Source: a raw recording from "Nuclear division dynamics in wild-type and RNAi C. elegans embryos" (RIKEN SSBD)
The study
A collection of 3D time-lapse recordings of early C. elegans embryos, either wild type or with one gene silenced by RNAi, made to measure nuclear division dynamics.

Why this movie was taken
It is one of several wild-type (N2) recordings in the collection, with no gene silenced; it was not picked for any particular event. It is label-free DIC: there is no fluorescent marker, and grey levels reflect optical relief, not the amount of any molecule. The six panels (three columns, two rows) are six focal planes of the same embryo, 3.5 µm apart, in reading order, so they are not six embryos, and a nucleus can pass from one panel to the next. Material between the planes or outside their range may be missed. Scale 0.158 µm per pixel. There are 180 frames, 40 s apart, from 0 to 119.3 min; time zero is the start of recording, and time since fertilisation is not recorded. Anterior is not marked. Each frame was shrunk and divided by its median brightness, so overall brightness changes over time cannot be interpreted. 21 frames are missing and appear black; these are gaps in the copy, not events.

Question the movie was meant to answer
When and where do nuclei divide in an unperturbed early embryo, and how do their number, position and appearance change over the recording?

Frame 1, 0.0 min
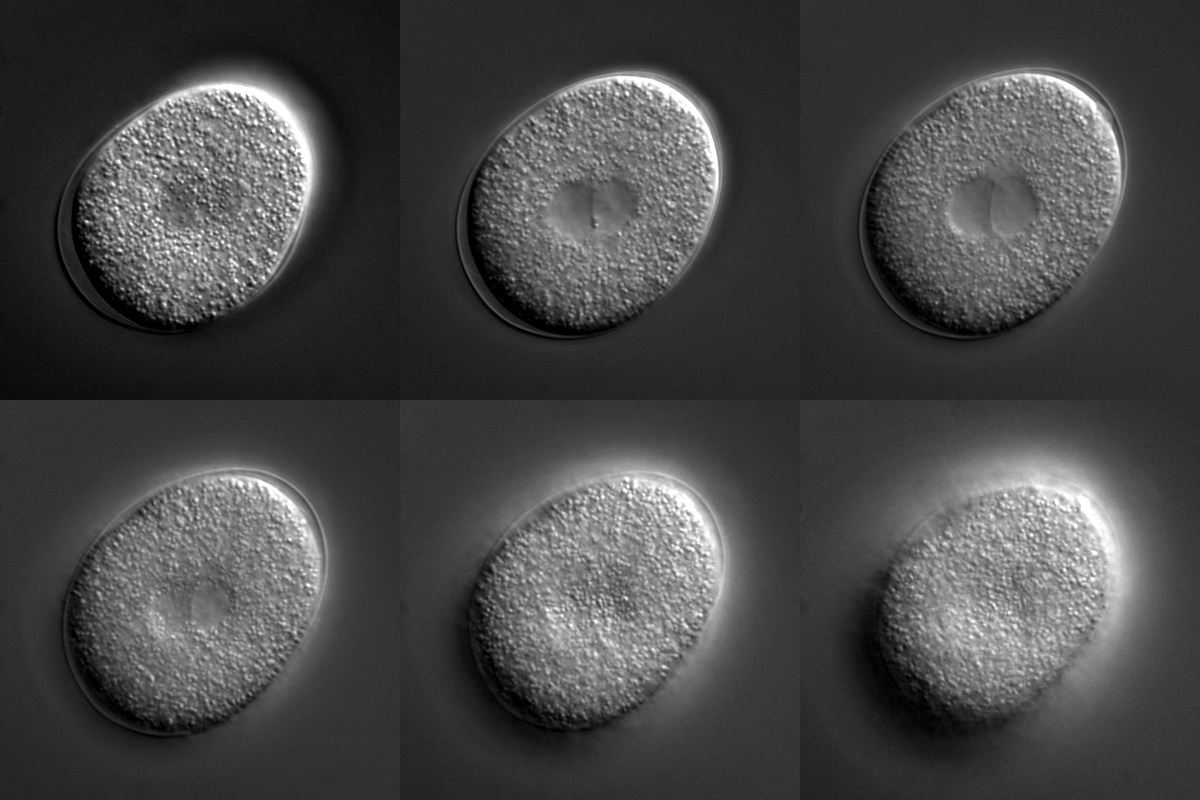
This is a one-cell *C. elegans* embryo inside its eggshell, its cytoplasm packed with yolk granules and other organelles that give the rough DIC texture. Nuclei exclude these granules, so they appear as smooth areas without any marker. After fertilisation, egg and sperm each contribute a pronucleus. From other work, microtubules from the sperm-derived centrosomes and dynein bring the pronuclei together, then centre and rotate the pair so that the spindle forms along the anterior–posterior axis. PAR polarity proteins then bias the pulling forces, making the first division unequal: a larger AB cell and a smaller P1, which later divide out of step. This unperturbed recording asks when and where such divisions occur, as a wild-type reference for RNAi embryos.

Now the zygote is at pronuclear apposition, before first mitosis. Two smooth pronuclei press together near the cell centre, with a distinct boundary still between them, so the parental genomes remain in separate envelopes. They are clearest in the second and third planes. Their boundary lies oblique to the long axis, so rotation is probably incomplete. No cleavage furrow is present. Large, smooth pronuclei without obvious nucleoli suggest late prophase, but DIC does not show chromosome condensation directly, and the anterior end cannot yet be assigned.

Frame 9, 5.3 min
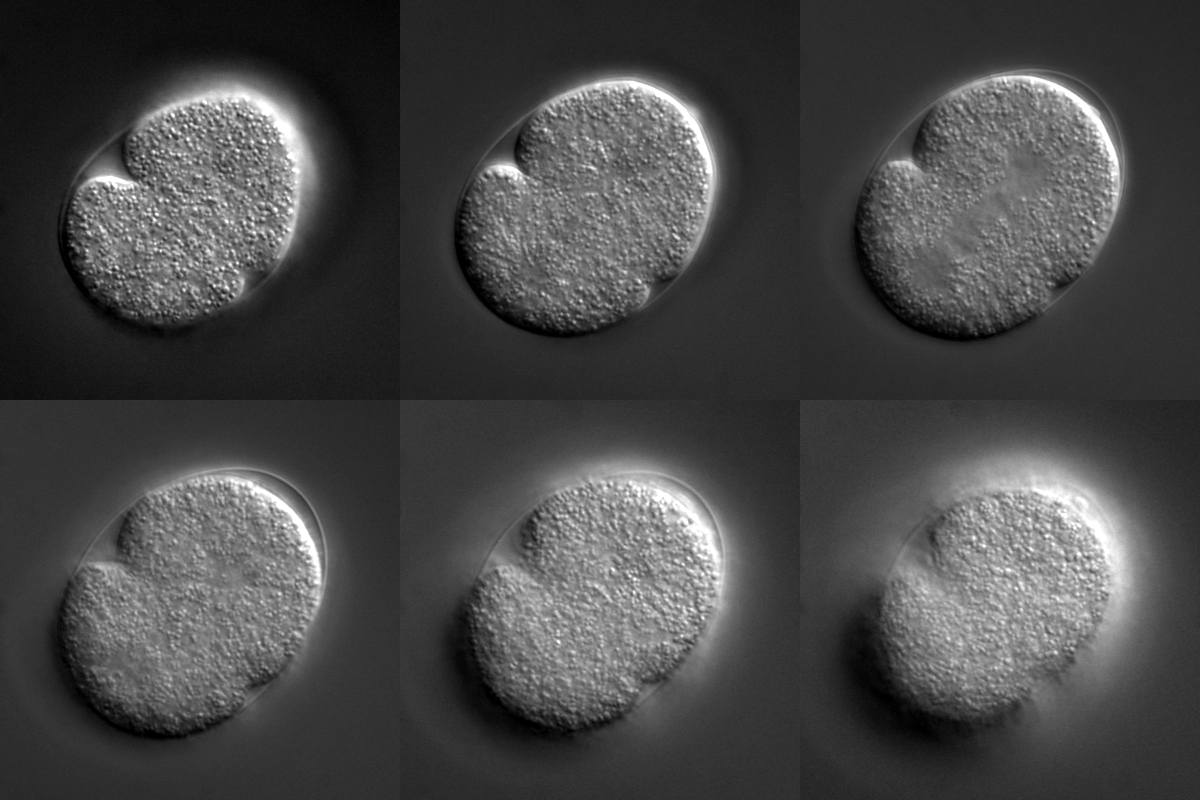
The zygote has passed through mitosis and is now in cytokinesis. The boundary between the paired pronuclei disappears between 0.7 and 1.3 min, marking the start of nuclear envelope breakdown, and leaves one shrinking clear zone. That zone lies across the cell at 2.0 min, turns obliquely by 2.7 min, and by 3.3–4.0 min has become two granule-poor areas set apart along the long axis, consistent with anaphase spindle elongation. The spindle therefore completed its alignment with that axis after envelope breakdown, within about 2 min.

Cortical indentations appear by 4.7 min. Over the next 40 s the one on one flank deepens sharply while its opposite stays shallow, and cytoplasm remains continuous between the halves. In other work, centralspindlin and aster cues direct RhoA to assemble an actomyosin ring midway along the spindle; its closure is often lopsided. Clear zones on either side, best seen in the third plane, probably mark the centrosomal asters, linked by a smooth spindle midzone. Re-formed daughter nuclei are not yet distinct.

The furrow sits slightly off-centre, so the larger side is tentatively AB (anterior), as expected if cortical forces pulled the spindle posteriorly.

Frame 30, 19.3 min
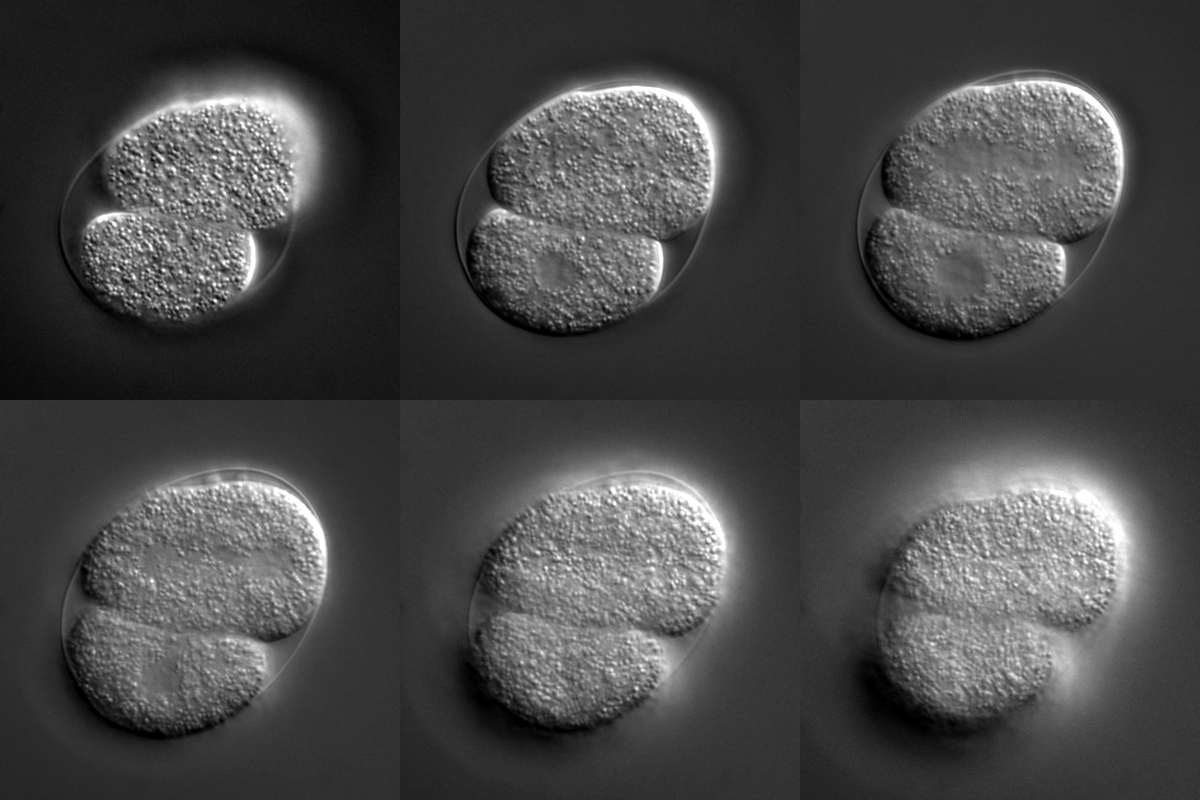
AB is now in anaphase while P1 still has a single nuclear region, so the two daughters are dividing out of step. This supports the earlier assignment of the larger cell as AB, and hence that side as anterior.

Cytokinesis had separated the cells by 8.0 min, when each held a small re-formed nucleus near the new boundary. Both nuclei moved inward and enlarged through 12–14.7 min, as expected from nuclear import during interphase. AB's round nucleus is still bounded at 15.3 min but only a diffuse clear area by 16.7 min, placing envelope breakdown between them. The clear zone lengthens from 17.3 min and now spans much of AB, without a clear furrow. P1's nucleus has a blurred outline, perhaps starting breakdown. In other work, PAR-dependent PLK-1 enrichment in AB and stronger checkpoint delay in P1 create this lag of about 2 min (PMC7859328).

AB lengthened and the AB–P1 contact swung round, mostly in the single step from 18.7 to 19.3 min. In other work, the AB skew at this division follows chiral counter-rotating cortical flows of its two halves, whose rate can be changed without altering spindle elongation (PMC7394549). That probably applies here, with the confining eggshell, but DIC shows no cortex. The skew helps place ABa and ABp.

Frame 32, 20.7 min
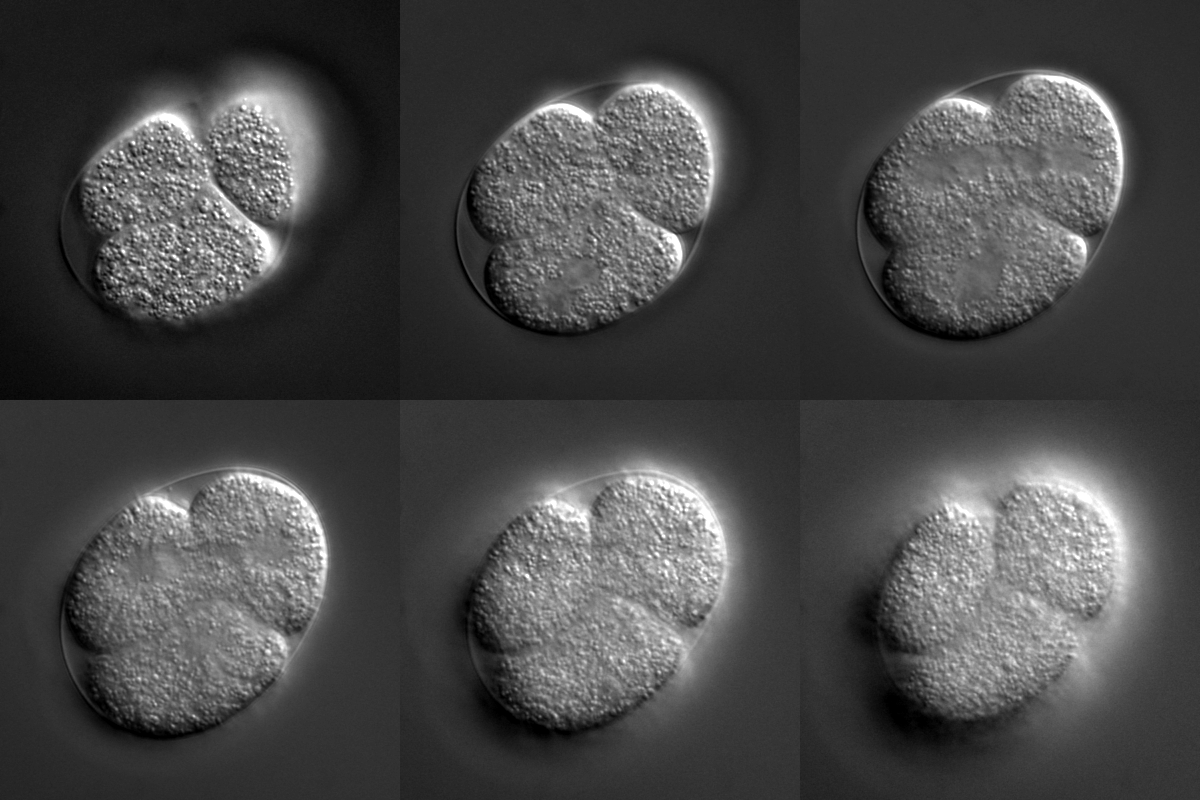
AB has entered cytokinesis, and its furrow is partitioning the cell across the spindle before P1 divides. At 20.0 min AB had only a shallow notch on the side facing away from P1. Within 40 s that notch became a deep cleft, and AB's two halves already look separate in the outer planes, while the clear zone still runs between them in the third plane. The ring is therefore closing unevenly around the spindle midzone, probably by actomyosin contraction as in the first division.

P1's contact surface now bulges toward the cleft, probably because the AB daughters round up and leave room between them. P1's round nuclear area has become irregular and less sharply bounded in the second and third planes, suggesting envelope breakdown and mitotic entry, roughly as AB finishes anaphase.

The skewed arrangement places one AB daughter nearer the anterior end, tentatively the future ABa, with its sister the likely ABp.

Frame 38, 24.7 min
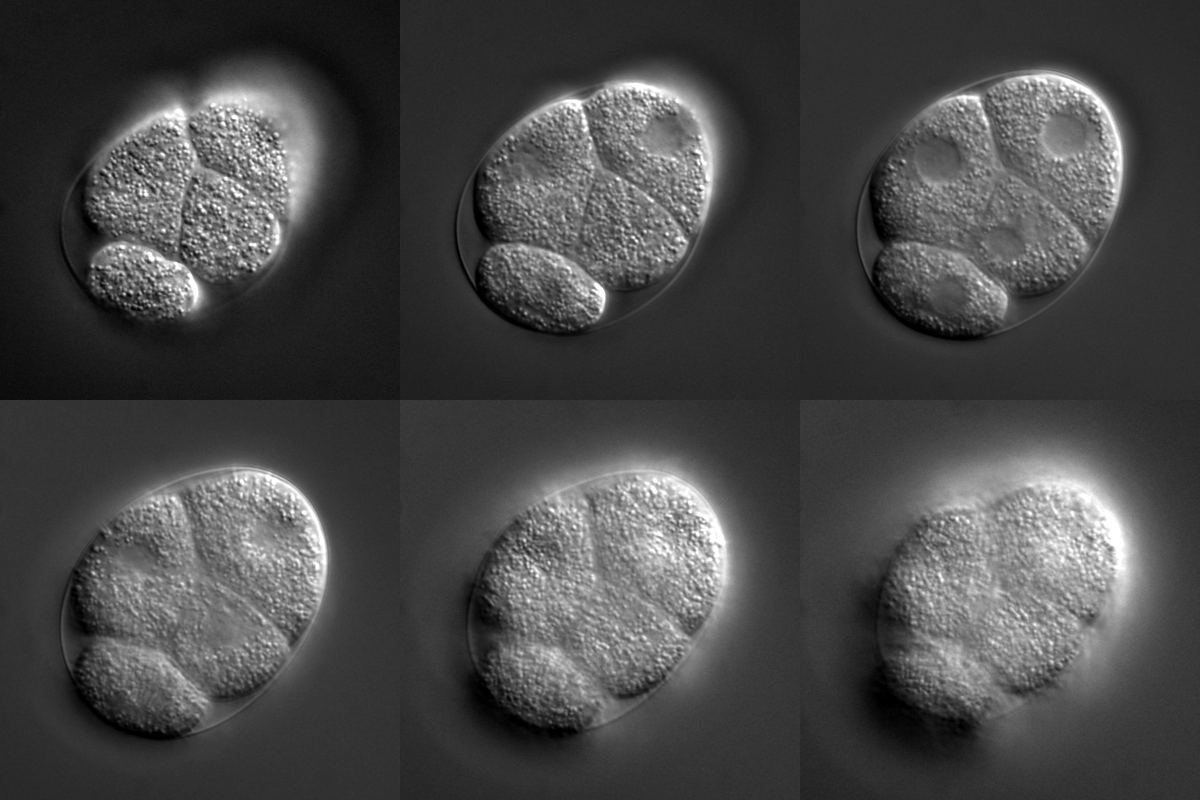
P1 has now divided unequally, giving the four-cell embryo its rhomboid layout. By 21.3 min a boundary separated the AB daughters, and by 22.0 min each held a small re-formed nucleus while P1 remained unfurrowed. P1's furrow appeared and cut deeply by 22.7 min, with two daughters distinct by 23.3 min, roughly 2–3 min after AB furrowed. This supports the earlier reading that P1 was entering mitosis.

The smaller cell at the posterior end is P2 and its larger sister is EMS, consistent with PAR polarity re-established in P1 displacing the spindle. ABp and EMS meet between ABa and P2, supporting the earlier ABa/ABp assignment and placing ABp dorsally. All four nuclei are visible in the third plane; the AB pair are rounder and larger, as expected from their earlier start on nuclear import.

The cleft between ABa and ABp has closed into a flattened contact, probably through adhesion and post-mitotic relaxation. P2 now touches both ABp and EMS, where other work places Notch and Wnt signalling respectively; DIC cannot show either.

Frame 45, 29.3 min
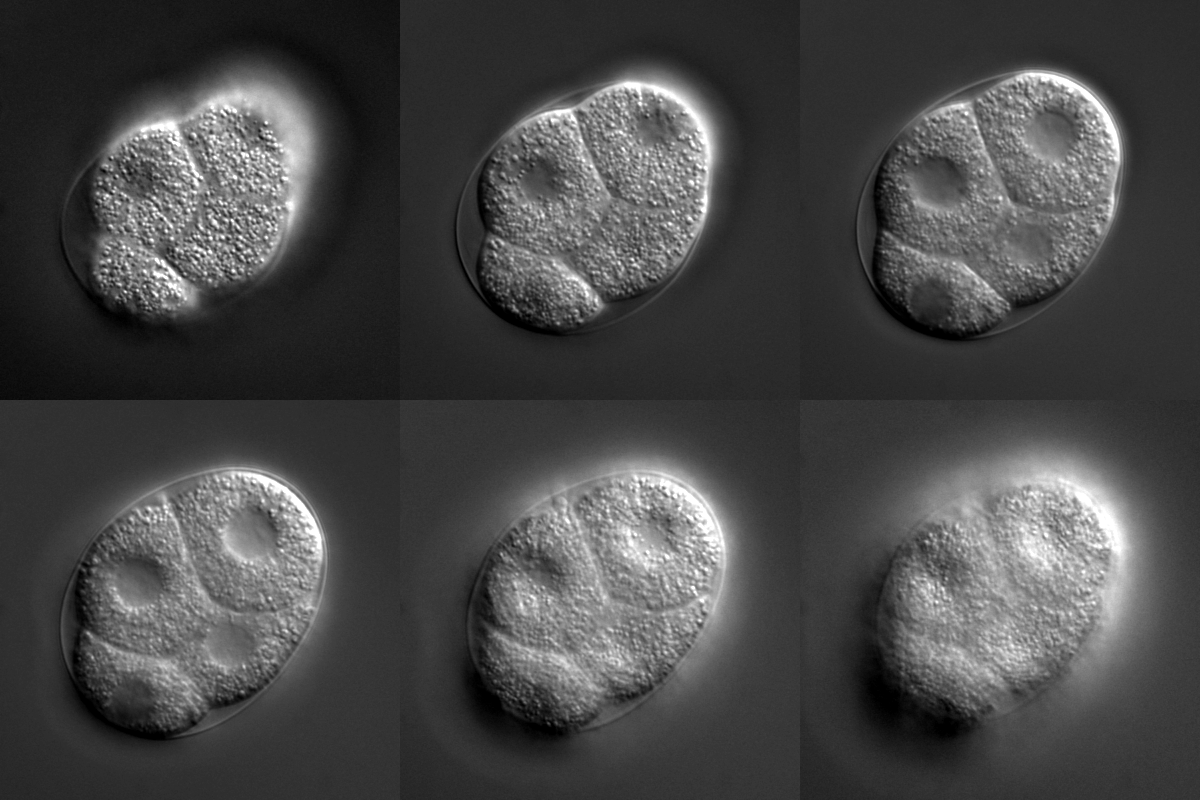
All four cells are in interphase or early prophase, and none has begun to divide. The ABa and ABp nuclei have grown and moved inward. ABp's nucleus is now clear from the second through the fourth plane rather than mainly in the third, so it has probably expanded in depth, as expected from continued nuclear import, rather than simply changed level. All four nuclei keep smooth outlines, so envelope breakdown has not begun. The similar appearance of the AB pair is consistent with their near-synchronous cycles.

EMS meanwhile has spread anteriorly along the ventral flank while ABa has extended between EMS and the shell's centre. Their contact, nearly perpendicular to the long axis at 24.7–26 min, has turned to lie about 45–50° from it, mostly between 26.7 and 28.0 min, and the ABa–ABp contact has lengthened. EMS's nucleus has moved away from P2, toward its cell's middle. P2 has changed from a rounded oval to a wedge, flattening against ABp and EMS. Post-mitotic cortical relaxation, cadherin-based adhesion and eggshell confinement probably drive this tighter packing, which maintains P2's contacts with both signalling partners.

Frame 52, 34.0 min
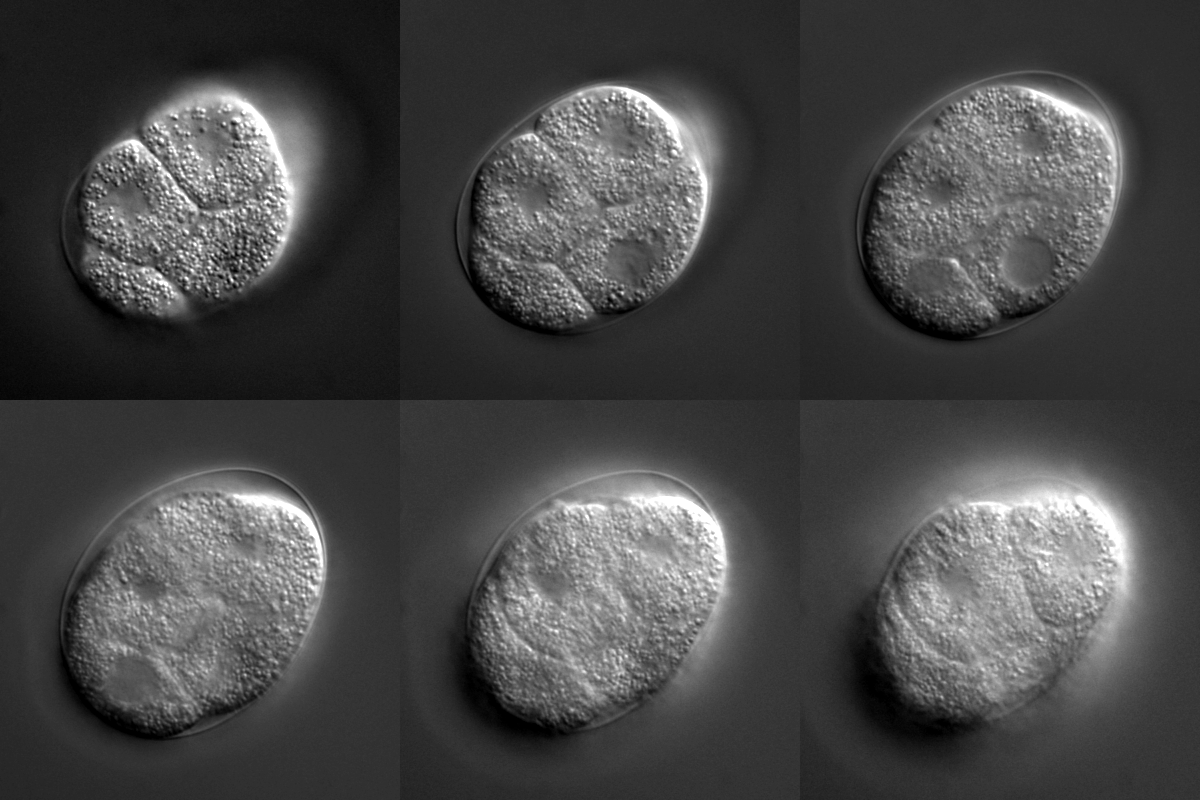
ABa and ABp have entered mitosis together and are now probably in late anaphase or early cytokinesis, while EMS and P2 lag. The AB pair's round nuclei lose their smooth outlines between about 30.7 and 32.0 min, indicating near-synchronous envelope breakdown. By 34.0 min each AB cell has granule-poor zones in the first and last planes, and the ABa–ABp boundary is sharp there but obscure between. This suggests spindles running mainly through the depth of the embryo, the future left–right axis. The gap between ABa and the anterior eggshell in the middle planes fits an early furrow seen end-on, though separate daughter nuclei are not resolved.

The near and far halves are laterally offset, so the spindles are probably tilting. In other work, chiral cortical actomyosin flow skews these divisions and establishes left–right asymmetry.

EMS's nucleus has enlarged and shifted from the third and fourth planes toward the second and third, still sharply bounded. P2 also keeps a nuclear area, supporting the lineage-specific delay.

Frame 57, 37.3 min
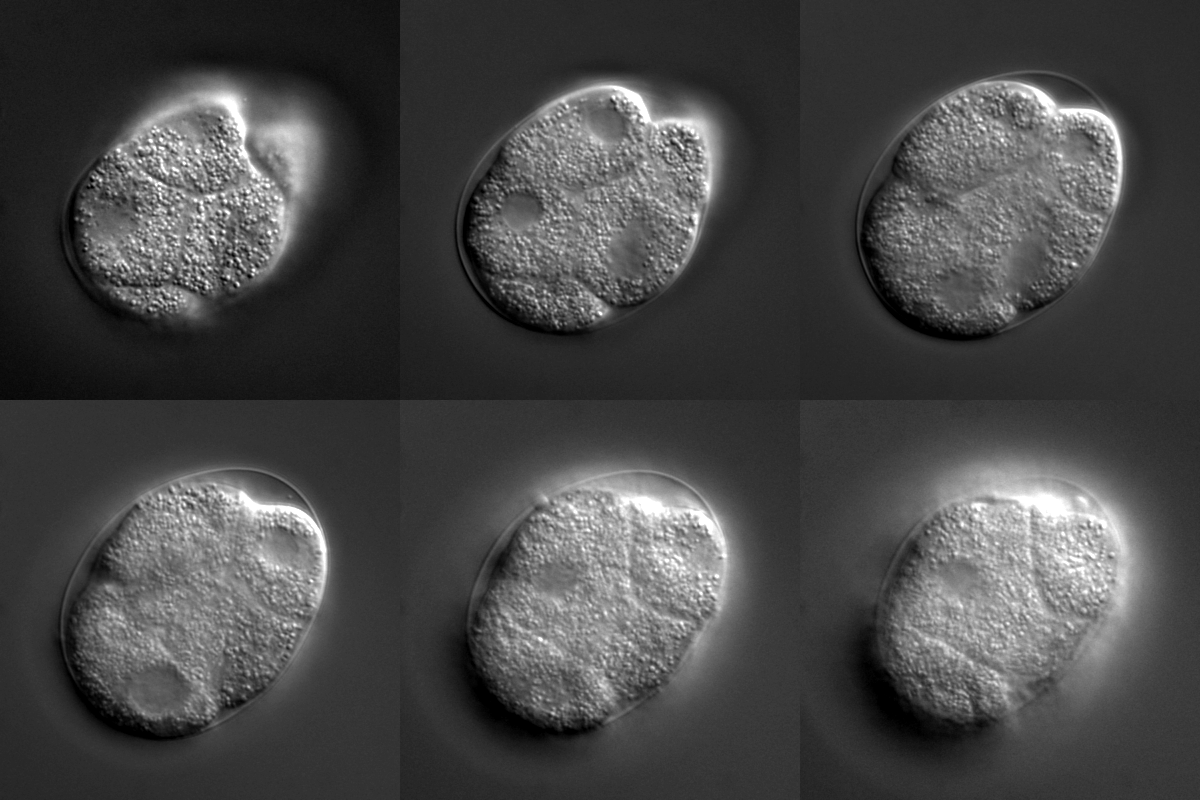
ABa and ABp have each completed division, giving a six-cell embryo, and EMS has now entered mitosis ahead of P2. By 35.3 min a cleft separates ABa's daughters at the anterior end, confirming the furrow suspected earlier. Between 36.0 and 37.3 min compact, smooth nuclei re-form in separated planes, with ABp's pair clearest in the second and in the fifth and sixth. This confirms that both spindles ran largely through the depth.

In each pair, the daughter in the deeper planes lies more anterior. In other work, the left daughters are displaced anteriorly by chiral cortical flow, so the deeper cells are tentatively ABal and ABpl.

EMS's round nucleus blurs at about 36.0 min and becomes an elongated clear zone by 37.3 min, indicating envelope breakdown roughly 4–5 min after the AB pair. No furrow is visible, and spindle alignment is unresolved. P2's nucleus remains sharply bounded in the fourth plane, so the germline precursor is still the slowest.

